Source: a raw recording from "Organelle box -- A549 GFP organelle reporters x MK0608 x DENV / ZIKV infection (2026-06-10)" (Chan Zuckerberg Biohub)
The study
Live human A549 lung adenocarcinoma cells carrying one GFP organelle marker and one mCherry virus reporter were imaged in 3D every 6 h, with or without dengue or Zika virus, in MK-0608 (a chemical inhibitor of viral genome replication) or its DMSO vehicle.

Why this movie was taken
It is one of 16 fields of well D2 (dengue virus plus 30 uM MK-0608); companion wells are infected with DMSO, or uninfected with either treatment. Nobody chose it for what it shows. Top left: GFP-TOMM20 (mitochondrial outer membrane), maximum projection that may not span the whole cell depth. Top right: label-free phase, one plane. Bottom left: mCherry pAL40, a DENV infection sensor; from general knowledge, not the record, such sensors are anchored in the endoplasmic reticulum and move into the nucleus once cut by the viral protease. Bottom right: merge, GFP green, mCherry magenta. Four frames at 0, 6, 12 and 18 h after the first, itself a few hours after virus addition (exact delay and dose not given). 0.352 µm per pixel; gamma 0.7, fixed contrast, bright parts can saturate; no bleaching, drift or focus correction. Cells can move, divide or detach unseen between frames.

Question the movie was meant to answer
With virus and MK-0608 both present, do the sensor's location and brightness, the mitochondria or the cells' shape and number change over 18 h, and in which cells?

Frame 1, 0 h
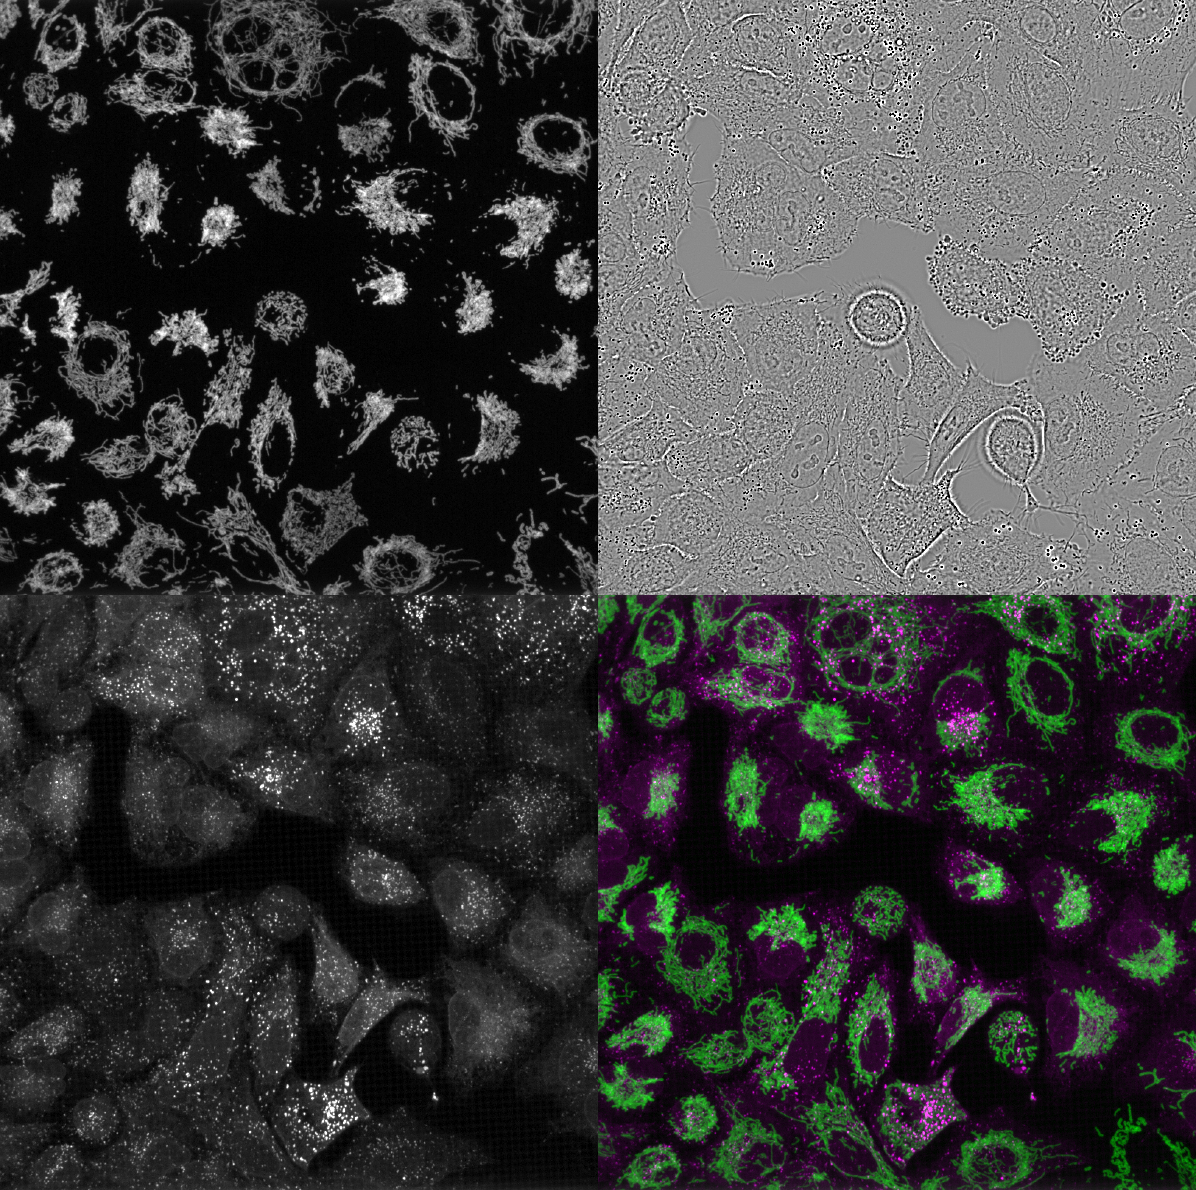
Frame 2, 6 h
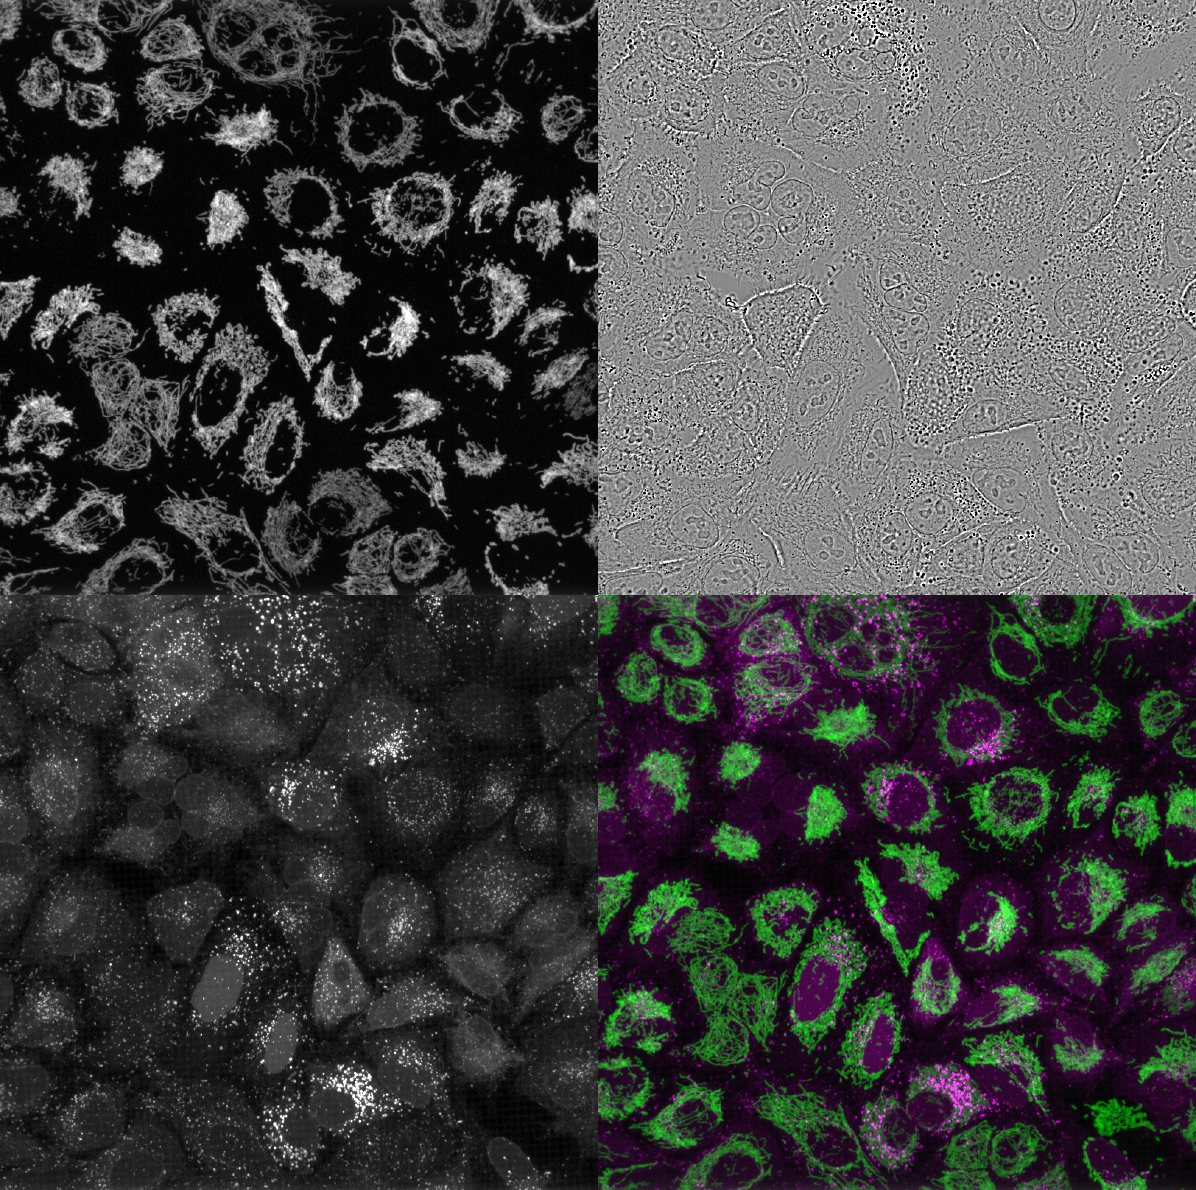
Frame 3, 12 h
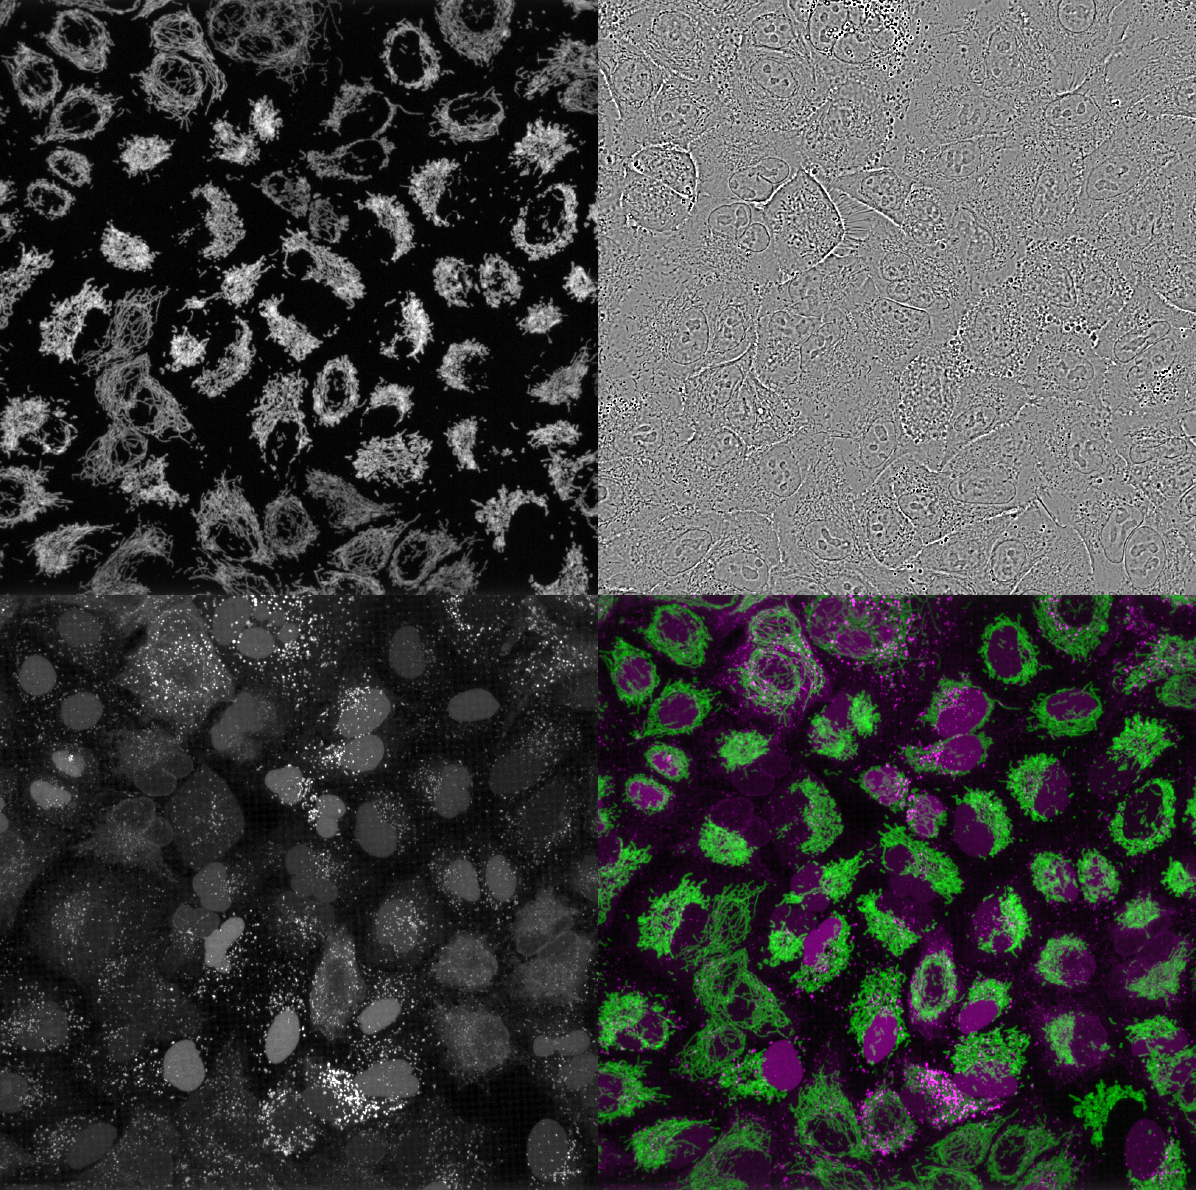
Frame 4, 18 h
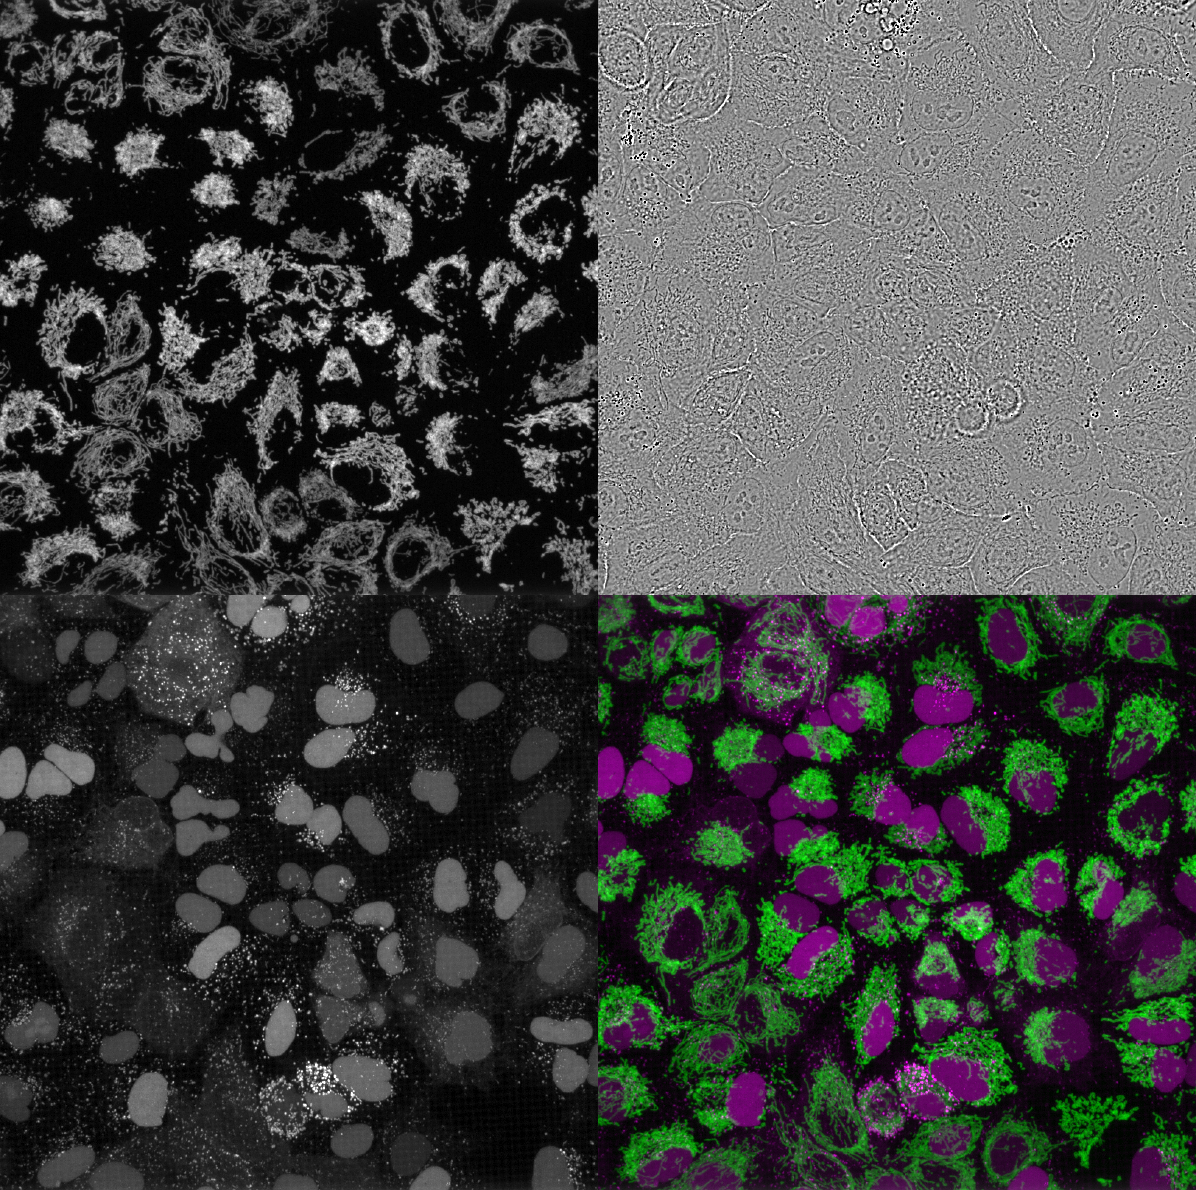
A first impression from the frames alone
Sensor relocates late and almost in step despite MK-0608: few nuclei at 6 h, over half at 12 h, most at 18 h. Frames show no convincing filled nucleus at 0 h, at least two at 6 h, about 35 of 55 at 12 h and about 56 of 67 at 18 h. An inhibitor of RNA copying should leave only protease translated from incoming genomes. That protease is made early, so on its own it would be expected to give a weak, early response. A delayed, steep rise that is still building fits residual genome copying reaching a protease threshold at about the same time in most cells. Slow cutting by a small, stable protease pool remains possible. Companion vehicle-treated dengue fields respond earlier and uninfected fields do not respond, so the drug probably delays the response without preventing it.

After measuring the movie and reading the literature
Dengue sensor responds about six hours late under antiviral
In dengue-infected lung cells given the antiviral MK-0608, the infection sensor still fills most nuclei in the two fields examined within 18 h of filming, but about one 6-h frame later than in two fields given only the solvent, for a reason these movies cannot settle.

What cannot be decided comes first. No RNA, replication-dead virus, protease inhibitor, dose series or replicate well is available, so the cause of the delay is inferred, not tested.

The delay itself is seen. In the main field the mCherry sensor starts in cytoplasm and perinuclear spots. Two nuclei are filled at 6 h, about 34-38 of 58 at 12 h and about 58 of 67 at 18 h. A detector checked on uninfected fields gives 1, 4, 19, 51 nuclei, and 1, 1, 20, 44 in another field of the same well. Two infected vehicle fields give 1, 22, 44, 47 and 2, 19, 40, 41; two uninfected fields stay at 0-2. Hand-placed points at 6 h agree: nucleus brighter than its surroundings by 1.3-fold in 2 of 29 and 2 of 28 drug-treated nuclei, 23 of 37 vehicle nuclei, and 3 of 42 uninfected nuclei. Drug fields at 12 and 18 h thus resemble vehicle fields at 6 and 12 h.

Brightness lags too. Nuclei already filled at 12 h brighten about 1.55-fold by 18 h with drug but about 1.1-fold in vehicle, which is nearing a plateau.

'Almost in step' goes too far. Net filling spreads across 6, 12 and 18 h, about 9 cells in the main field do not respond, and 6-h frames cannot measure synchrony.

The reader also argued that a late, steep rise favours residual copying. I still lean that way (about 55%), but the evidence is weaker than it looks. My first test found no faint signal before filling. A wider one did: at 6 h nuclear intensity exceeds that of uninfected cells in both drug fields, and in the second field the nuclear ratio is raised too. Slow cutting by protease from incoming genomes (about 22%) would also give this, and out-of-focus ER or background could contribute. A difference between single wells is open as well (about 18%); a sparser drug field is equally late, so crowding is unlikely.

Projection or display is unlikely to create sharp nuclei with emptied cytoplasm only in infected wells, though it could affect the faint 6 h signal.

There is no source paper. The nearest work I opened, FlavER (PMC9640912), shows a similar dengue sensor filling from about 8 h, half maximum near 14 h. MK-0608's cited EC50 is 5-15 uM for flaviviruses including dengue (PMC4862633), making partial escape at 30 uM plausible, although 11 uM nearly cleared Zika antigen in Vero. Delay by a partial antiviral is an expected kind of result. What remains is a per-nucleus lag in one well, worth repeating with replicate wells and replication-dead virus.

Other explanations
1) Protease from incoming genomes only, cutting slowly (about 22%). FOR: faint early nuclear signal at 6 h in both drug fields; stable protease plus new sensor would go on filling nuclei. AGAINST: the largest gain is after 6 h, not early. Not excluded.

2) Difference between single wells in virus dose, timing or position, with little drug effect (about 18%). FOR: one well per arm. AGAINST: D2_13 is sparser than the main field and still late, which speaks against crowding but not against a well effect.

3) Drug added late, degraded or poorly activated in A549: sub-cases of the leading explanation, not separable; the record gives no addition time.

4) Artefact of projection, drift, focus or display (under 3%). GFP projection does not bear on the sensor counts. How the mCherry plane was projected is not stated; out-of-focus ER over nuclei could make or hide the faint 6 h signal, but not the sharp-edged nuclei with emptied cytoplasm, which the same processing does not give in uninfected fields.

5) Cell death or leakage (about 2%). Cells with mitochondrial networks fill the field at 18 h; some rounded or fragmented cells are present. Not scored cell by cell.

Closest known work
Nearest opened: PMC9640912, FlavER, an ER-anchored dengue protease reporter in U2OS. Nuclear signal begins about 8 h and reaches half maximum about 14 h after infection on average (n=23 cells); mock shows none. Same kind of sensor and time scale; no polymerase inhibitor in the passages read. It describes a linear nuclear increase, so a late, steady rise is not by itself a special sign.

PMC4862633 (opened): 7DMA (the same compound as MK-0608, from general knowledge) against Zika in Vero; 11 uM almost completely blocks antigen; addition can wait to about 10 h. Same drug; different virus, cell line and readout.

PMC5697845 and PMC7229856: abstract only, not opened; another NS3 sensor, and NS5 control of genome translation.

Left as new: only the per-nucleus lag with this drug, in two fields of one well.

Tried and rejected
First detector called 23-42 'filled' nuclei per uninfected frame; discarded. Second detector is usable but undercounts. Centroid matching gave only 10-17 pairs per interval and may favour immobile cells. First early-rise test used one drug field and one uninfected field and found no ratio rise (0.73 against 0.76, p=0.99). Extending it to D2_13 and a second uninfected field overturned 'no early rise': I withdraw that claim. Tighter synchrony than vehicle: not found, but 6-h sampling cannot test it. A search for replication-dead virus work could not run.

